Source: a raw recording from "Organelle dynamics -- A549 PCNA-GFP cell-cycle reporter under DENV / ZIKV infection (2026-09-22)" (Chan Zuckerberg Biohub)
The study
Live A549 human lung adenocarcinoma cells, endogenously tagged with PCNA-GFP, were left uninfected or infected with dengue or Zika virus at MOI 5 (70,000 cells seeded per well) and imaged in 3D on a combined label-free and light-sheet microscope. The collection covers 28 fields per condition, one well each, to follow organelle and cell-cycle dynamics during infection; nobody chose this field for what it shows.

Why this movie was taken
It is one field of the dengue well. Left panel: PCNA-GFP fluorescence (white), a reporter of DNA replication foci in S phase. Right panel: label-free phase of the same field, one plane. No channel reports which cells are infected. 91 frames, 30 min apart, from 3 to 48 h after infection; virus was added before filming. 0.227 µm per pixel. Fluorescence is a projection that may not span the cells' whole depth, shown with gamma 0.55 and fixed contrast; the brightest parts can saturate. Bleaching, drift and focus are not corrected. Fields of one well can overlap, so they are not independent replicates.

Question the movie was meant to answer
How do the PCNA signal, and the shape, number and behaviour of the cells, change or stay the same over time in a culture exposed to dengue virus?

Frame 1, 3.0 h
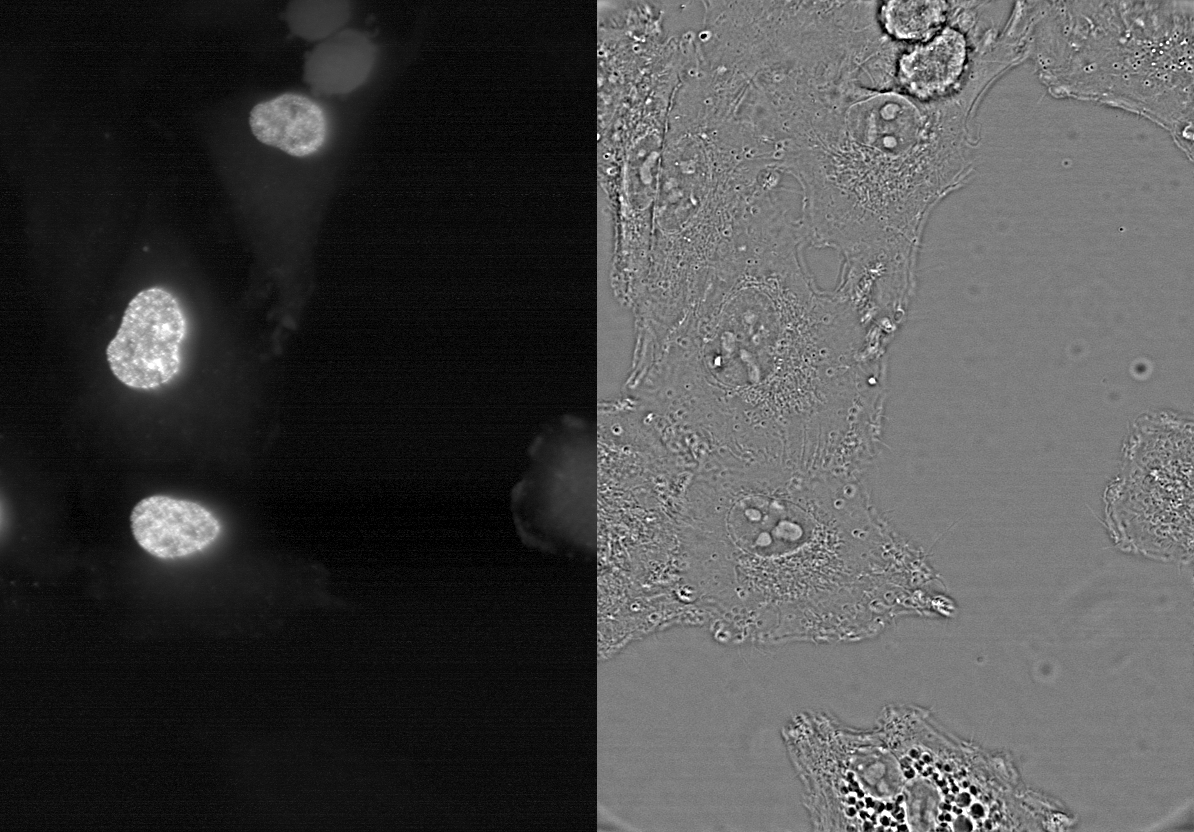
These are A549 lung epithelial cells, spread in a loose sheet with open substrate beside it. PCNA is the sliding clamp that holds DNA polymerase on its template: it is spread through the nucleoplasm in G1 and G2, gathers into foci at replication sites in S phase, and disperses through the cell when the nuclear envelope breaks down at mitosis. Dengue is an RNA virus known to replicate on ER membranes in the cytoplasm, so any effect on PCNA would be indirect, through cell-cycle control, stress or death. At 3 h, entry and early translation are probably under way, but nothing here shows which cells are infected.

Three flat cells have strong nuclear PCNA. The largest nucleus carries many foci, some merged into bigger clusters, but on a still-filled nucleoplasm, suggesting about mid S phase; the one below is more finely mottled, perhaps earlier in S. Phase shows intact nucleoli and granular, organelle-rich cytoplasm around these nuclei. Two rounded cells at the top hold dim, diffuse PCNA, which fits mitosis or a newly divided pair, though rounding before death is possible. Other nuclei visible in phase, including two within droplet-filled cytoplasm at the bottom (one cell or two), lack clear PCNA signal: they may be out of cycle, poorly expressing, or outside the projected depth.

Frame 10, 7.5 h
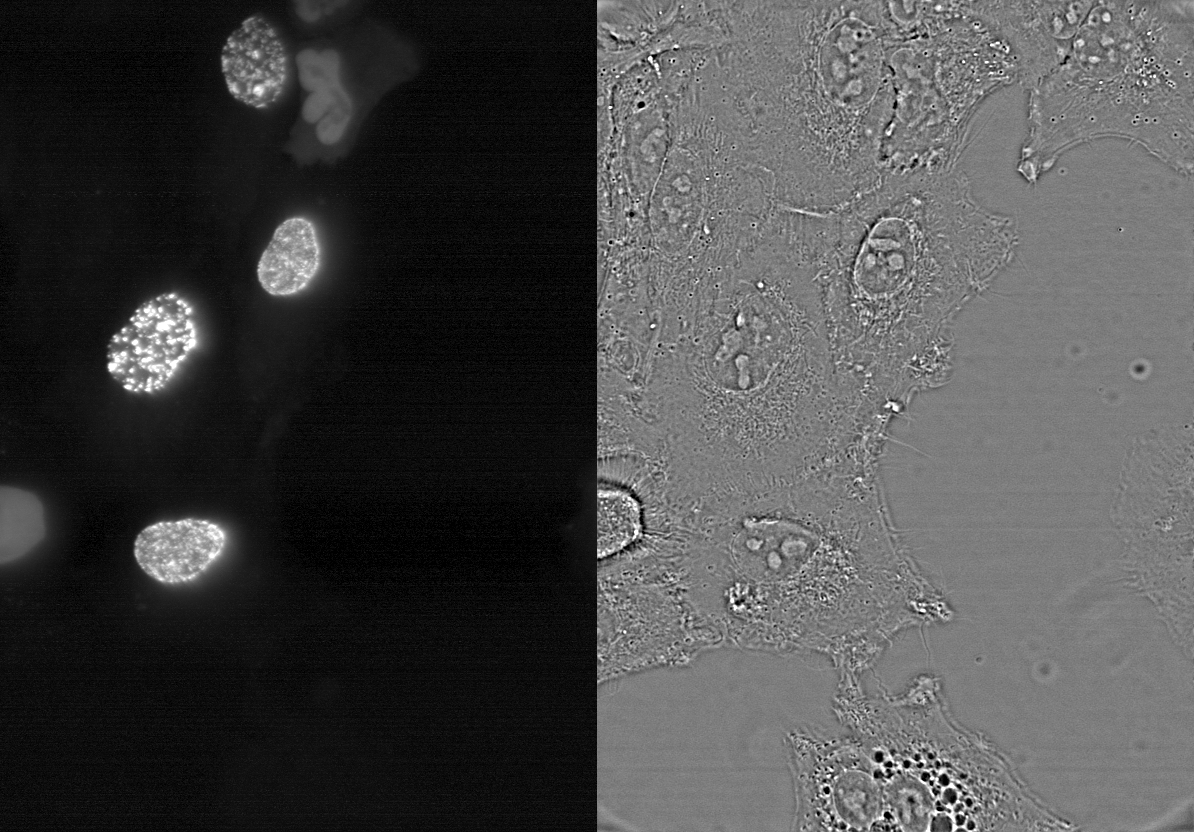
The cell cycle keeps running in this dengue-exposed culture. In the largest nucleus, PCNA passes from fine foci lining the nuclear rim at 4-6 h to large, separate foci on a darkened nucleoplasm by 7.5 h. This is the known late-S pattern, with clamps concentrated on late-replicating heterochromatin. The nucleus below also gains rim foci, consistent with mid S, while the cell above it migrates down the sheet and its nucleus stays finely mottled.

The rounded pair has flattened. One cell now shows a dim, lobed nucleus with PCNA re-imported, favouring daughters in early G1 over death. The coarsely focal nucleus beside it entered from outside the field; late S is too advanced for a fresh daughter.

At the left edge, a cell rounds up between 7.0 and 7.5 h, held by retraction fibres, with PCNA evenly dispersed: probably mitotic entry after envelope breakdown. None of this indicates a viral block.

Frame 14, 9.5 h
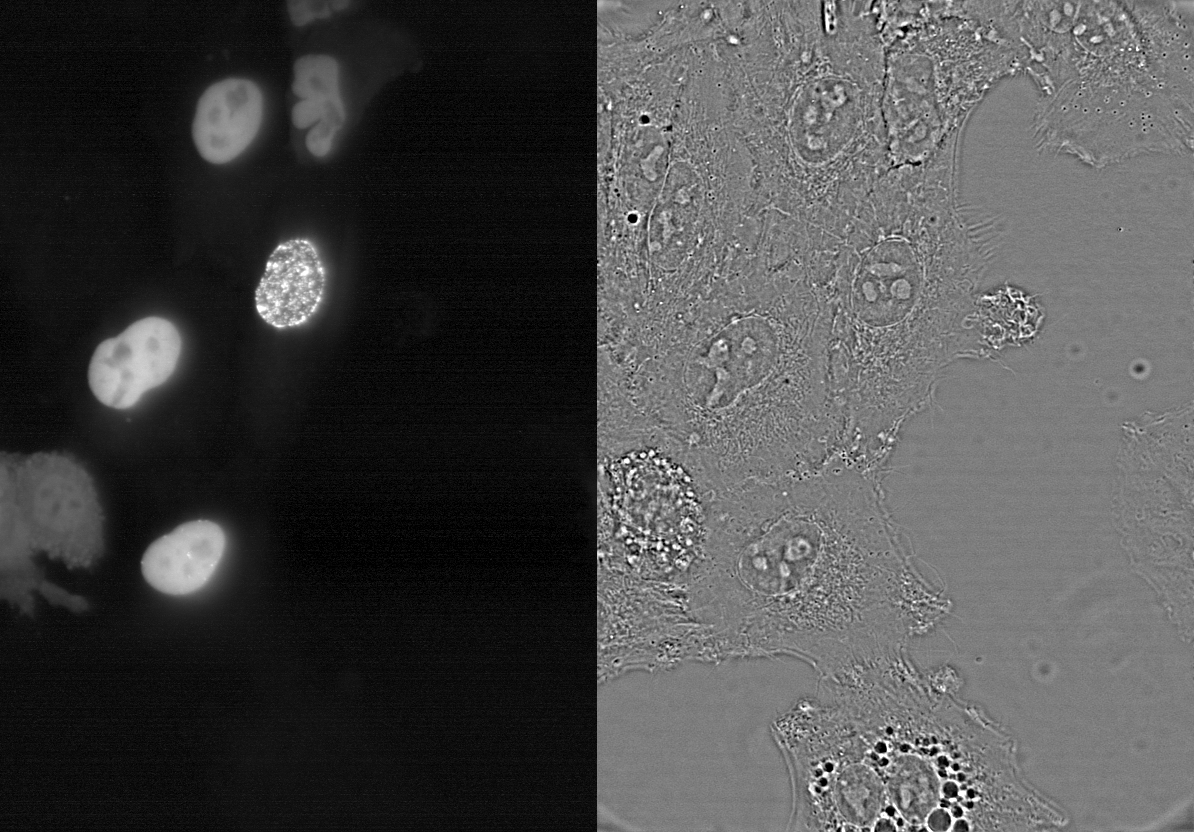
Three cells finish replicating their DNA and enter G2 in quick succession. The largest nucleus keeps only scattered PCNA foci at 8.0 h and is almost uniform by 8.5 h; the topmost nucleus clears between 8.0 and 8.5 h. The lowest passes from mid S to coarse late-S clusters by 9.0 h and holds only a few foci at 9.5 h. As replication ends, clamps are probably unloaded, known to involve the ATAD5 complex, and PCNA refills the nucleoplasm, leaving nucleoli dark. A shared stall is less likely: each shows late-S foci first, and the fourth nucleus still advances, gaining sharper rim and interior foci typical of mid S.

The rounded cell at the left edge respreads from 8.5 h with a blebbed margin. A faint nucleus with nucleolus-like gaps appears within its dispersed PCNA, favouring mitotic exit over apoptosis, although the division itself is not visible. The lobed, probably G1 nucleus stays focus-free. Dengue has not visibly blocked S phase in these cells, whose infection status is unknown.

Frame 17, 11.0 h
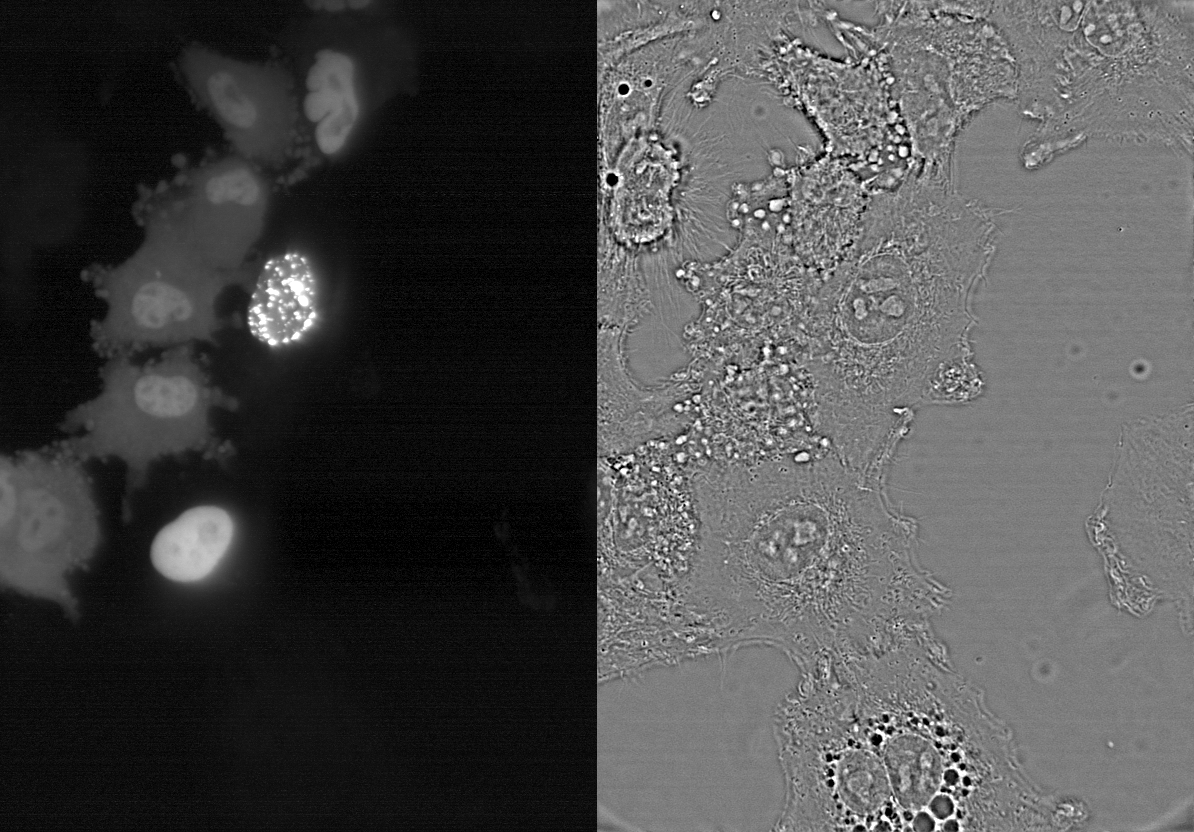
Two G2 cells complete mitosis within this interval, so dengue exposure has not stopped them entering or leaving M phase. In the topmost cell, the nuclear envelope has broken down by 10.0 h, spreading PCNA through the cell, which is round by 10.5 h. The largest nucleus loses its nucleoli and turns grainy at 10.0 h, fitting prophase, then reaches anaphase by 10.5 h, with PCNA excluded from two chromatin bars. By 11.0 h four daughters respread with blebbing margins, and PCNA is returning to their small, reformed nuclei. Visible G2 lasted only about 1.5-2 h, arguing against arrest there.

A PCNA-dim cell at the upper left rounds up and shows two separating chromatin bars in phase at 11.0 h, so for this cell my earlier "out of cycle" option is wrong; weak expression or limited depth is likelier. A second nucleus beside the left-edge cell supports its recent division. Meanwhile the remaining replicating nucleus coarsens its foci toward late S, and the lowest stays in G2.

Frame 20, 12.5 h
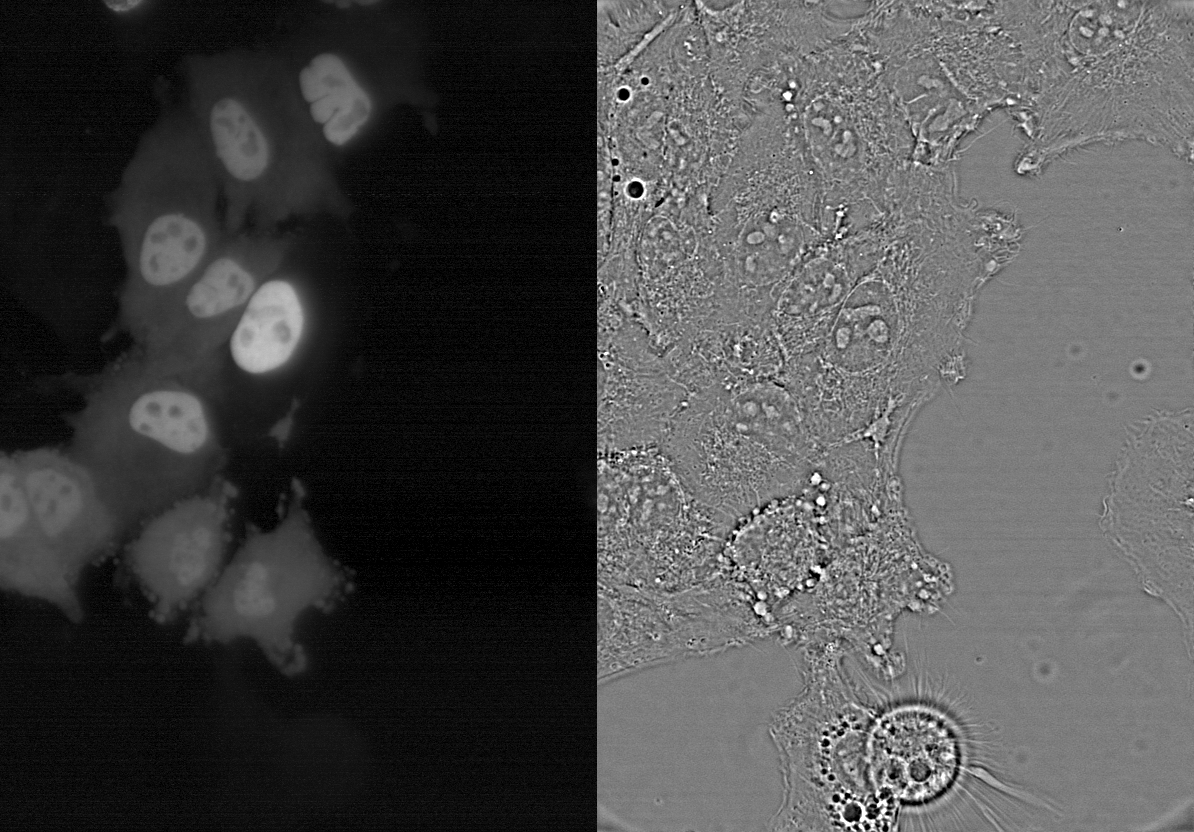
The last followed replicating nucleus leaves S phase and the G2 cell below it divides, so cycling continues through 12.5 h. In the first, late-S PCNA clusters give way within 30 min to an almost even nucleoplasm with a speck or two left, suggesting rapid clamp unloading into G2. The other is round by 12.0 h, with PCNA dispersed around a faint chromatin plate, probably metaphase. By 12.5 h two blebbing daughters are reforming nuclei, about 3 h after its last foci. At the top edge, another nucleus with foci begins to enter the field, so replication is not over in the culture.

The earlier daughters have flattened and their nuclei have grown, with PCNA re-imported around dark nucleoli and no foci, consistent with G1. The left-edge pair lags: its nuclear PCNA barely exceeds the cytoplasm, perhaps from slow import or because the cell remains thick.

A PCNA-dim, droplet-rich cell rounds up on retraction fibres, probably entering mitosis, though death is possible. Its neighbouring nucleus stays in flat cytoplasm, so the droplet-filled area probably holds two cells.

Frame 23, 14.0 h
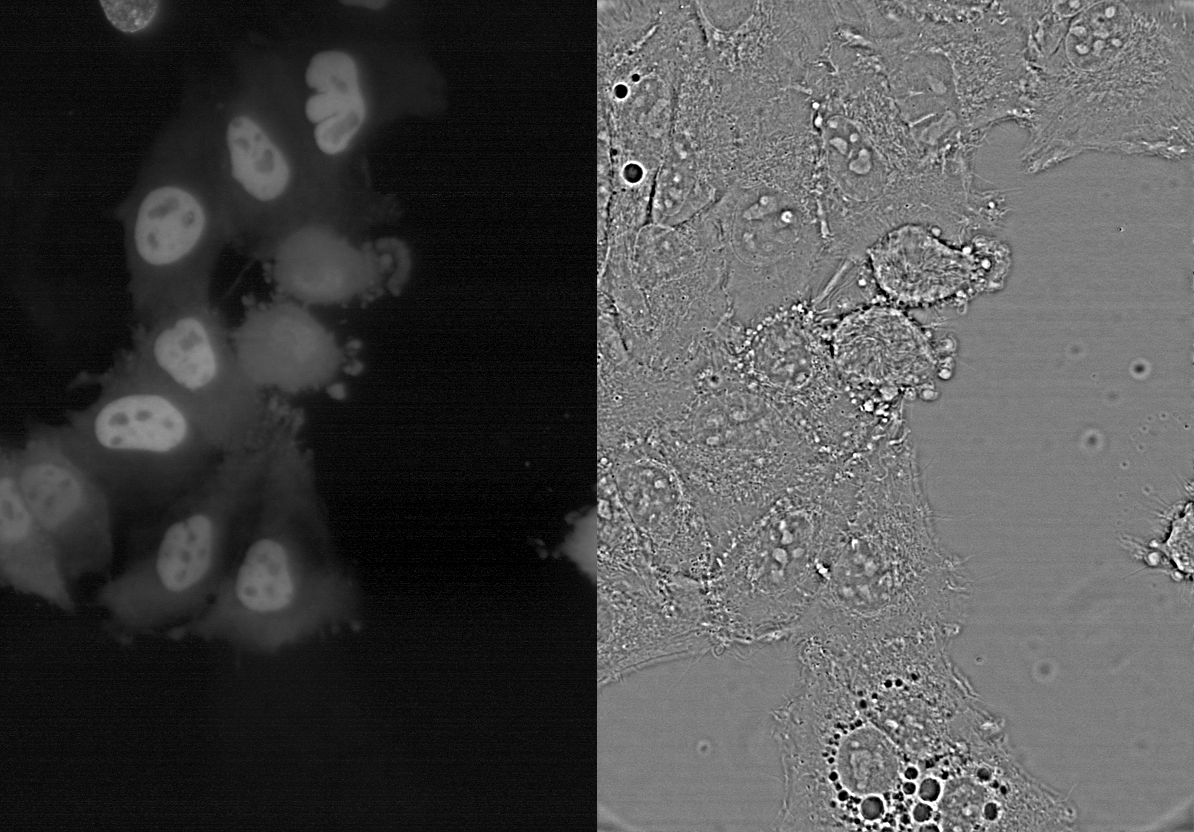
The last cell I followed out of S phase now divides, so each of the four nuclei seen replicating earlier has gone through mitosis under dengue exposure. At 13.0 h its PCNA is still nuclear, slightly mottled around nucleoli with ragged edges, at most early prophase. By 13.5 h the cell is round, with PCNA dispersed and excluded from a dark metaphase plate, so the envelope broke down within that half hour; by 14.0 h two daughters bleb as they respread. Its G2 was again short, about 2 h.

The daughters just below flatten and re-import PCNA into smoother nuclei with no foci. One sends a process back up from 13.0 h, probably re-covering substrate along its mother's retraction fibres. The earlier daughters also stay focus-free, consistent with G1, while the left-edge pair keeps its weak nuclear enrichment.

The droplet-rich cell respreads by 13.0 h, favouring mitosis over death, though I cannot confirm two daughter nuclei. At the right edge, a flat cell retracts and reappears rounded and blebbing with dispersed PCNA: probably mitotic, but mostly out of view.

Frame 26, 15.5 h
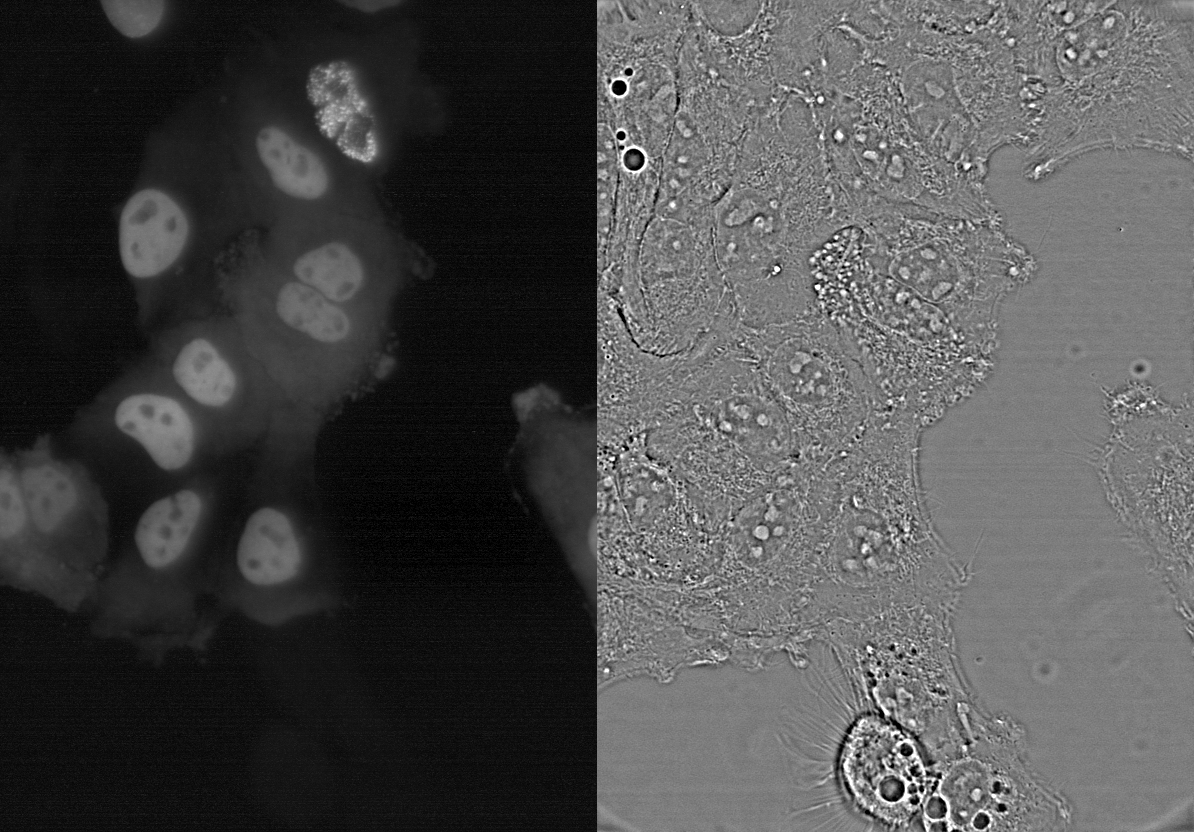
The first new round of DNA replication begins in a cell followed through G1. The lobed nucleus, focus-free since about 7.5 h, is still even at 15.0 h but by 15.5 h is packed with bright PCNA foci on a depleted nucleoplasm. That fits S-phase entry, when clamp loader RFC is known to place PCNA on DNA at many origins. Its G1 thus lasted roughly 12 h if it was born near 3-4 h. The daughters born around 10.5-12.5 h remain focus-free, as expected at their age.

The newest daughters reform PCNA-importing nuclei by 14.5 h and then spread, their blebs fading. Their nuclei move side by side and no clear cell border separates them, so overlap or failed cytokinesis are both possible.

The right-edge cell also respreads, supporting mitotic exit. Three nuclei among the droplet-rich cells support the earlier division there. One of these cells rounds abruptly by 15.5 h, perhaps for mitosis, though stress or death is not excluded.

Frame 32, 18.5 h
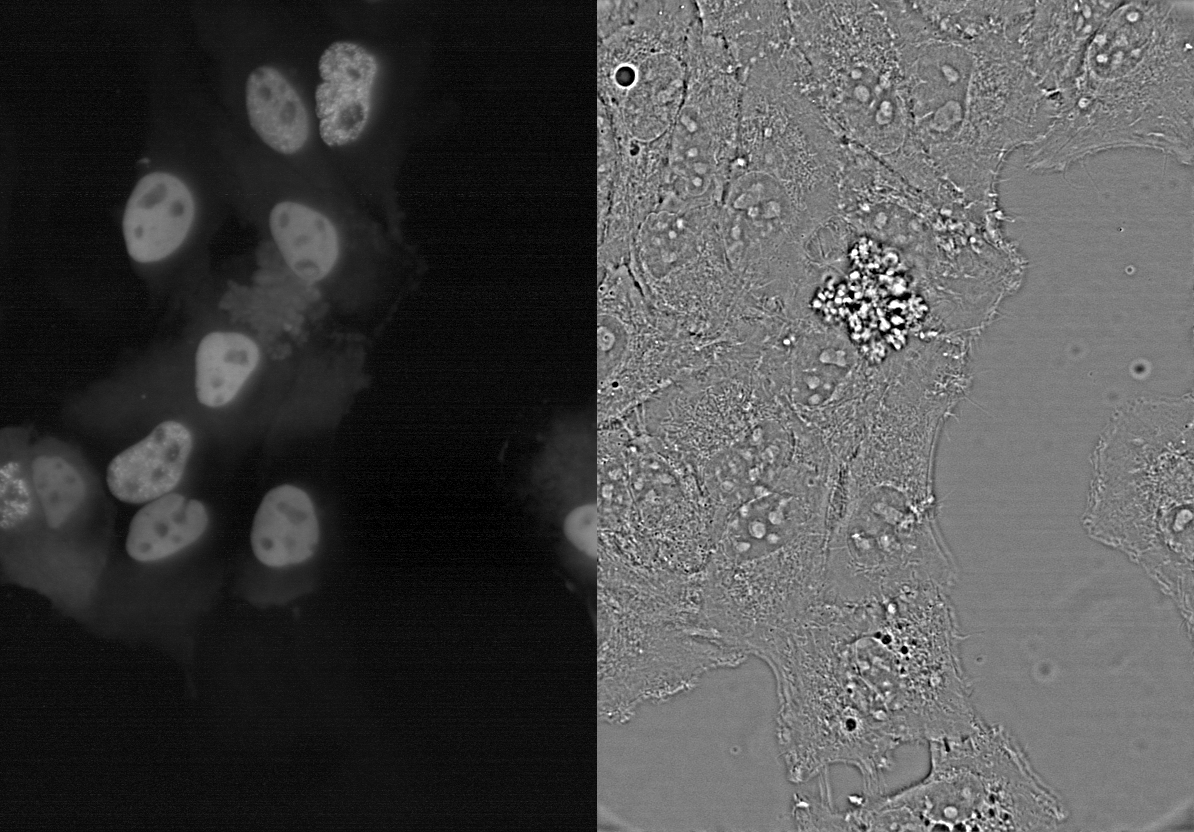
One of the two youngest daughters dies about 4 h after its birth, probably by apoptosis. Its nucleus is intact at 17.5 h; by 18.0 h the cell contracts into PCNA-containing blebs, and by 18.5 h it is a compact cluster of bodies with no recognisable nucleus. Caspase-activated ROCK1 is known to drive such blebbing (PMC11139034). Its sister keeps a smooth nucleus in flat cytoplasm, favouring overlap over failed cytokinesis. Dengue, a faulty division or light stress could each explain this single death.

Meanwhile, more G1 cells enter S phase. Beside the lobed nucleus, one turns grainy at 17.0 h and focal by 17.5 h; a second, lower nucleus follows by 18.0 h, each about 7 h after birth. One left-edge daughter is also focal by 18.0 h, after roughly 10 h, while its neighbour in the same dim cytoplasm stays even. In the lobed nucleus and the first two, bright early foci soften to finer mottling, probably as replication spreads across more sites, although the fading is steep in the two newer ones. Other nuclei remain focus-free.

The rounded droplet-rich cell becomes two blebbing masses at 16.0 h, then respreads, favouring division over death.

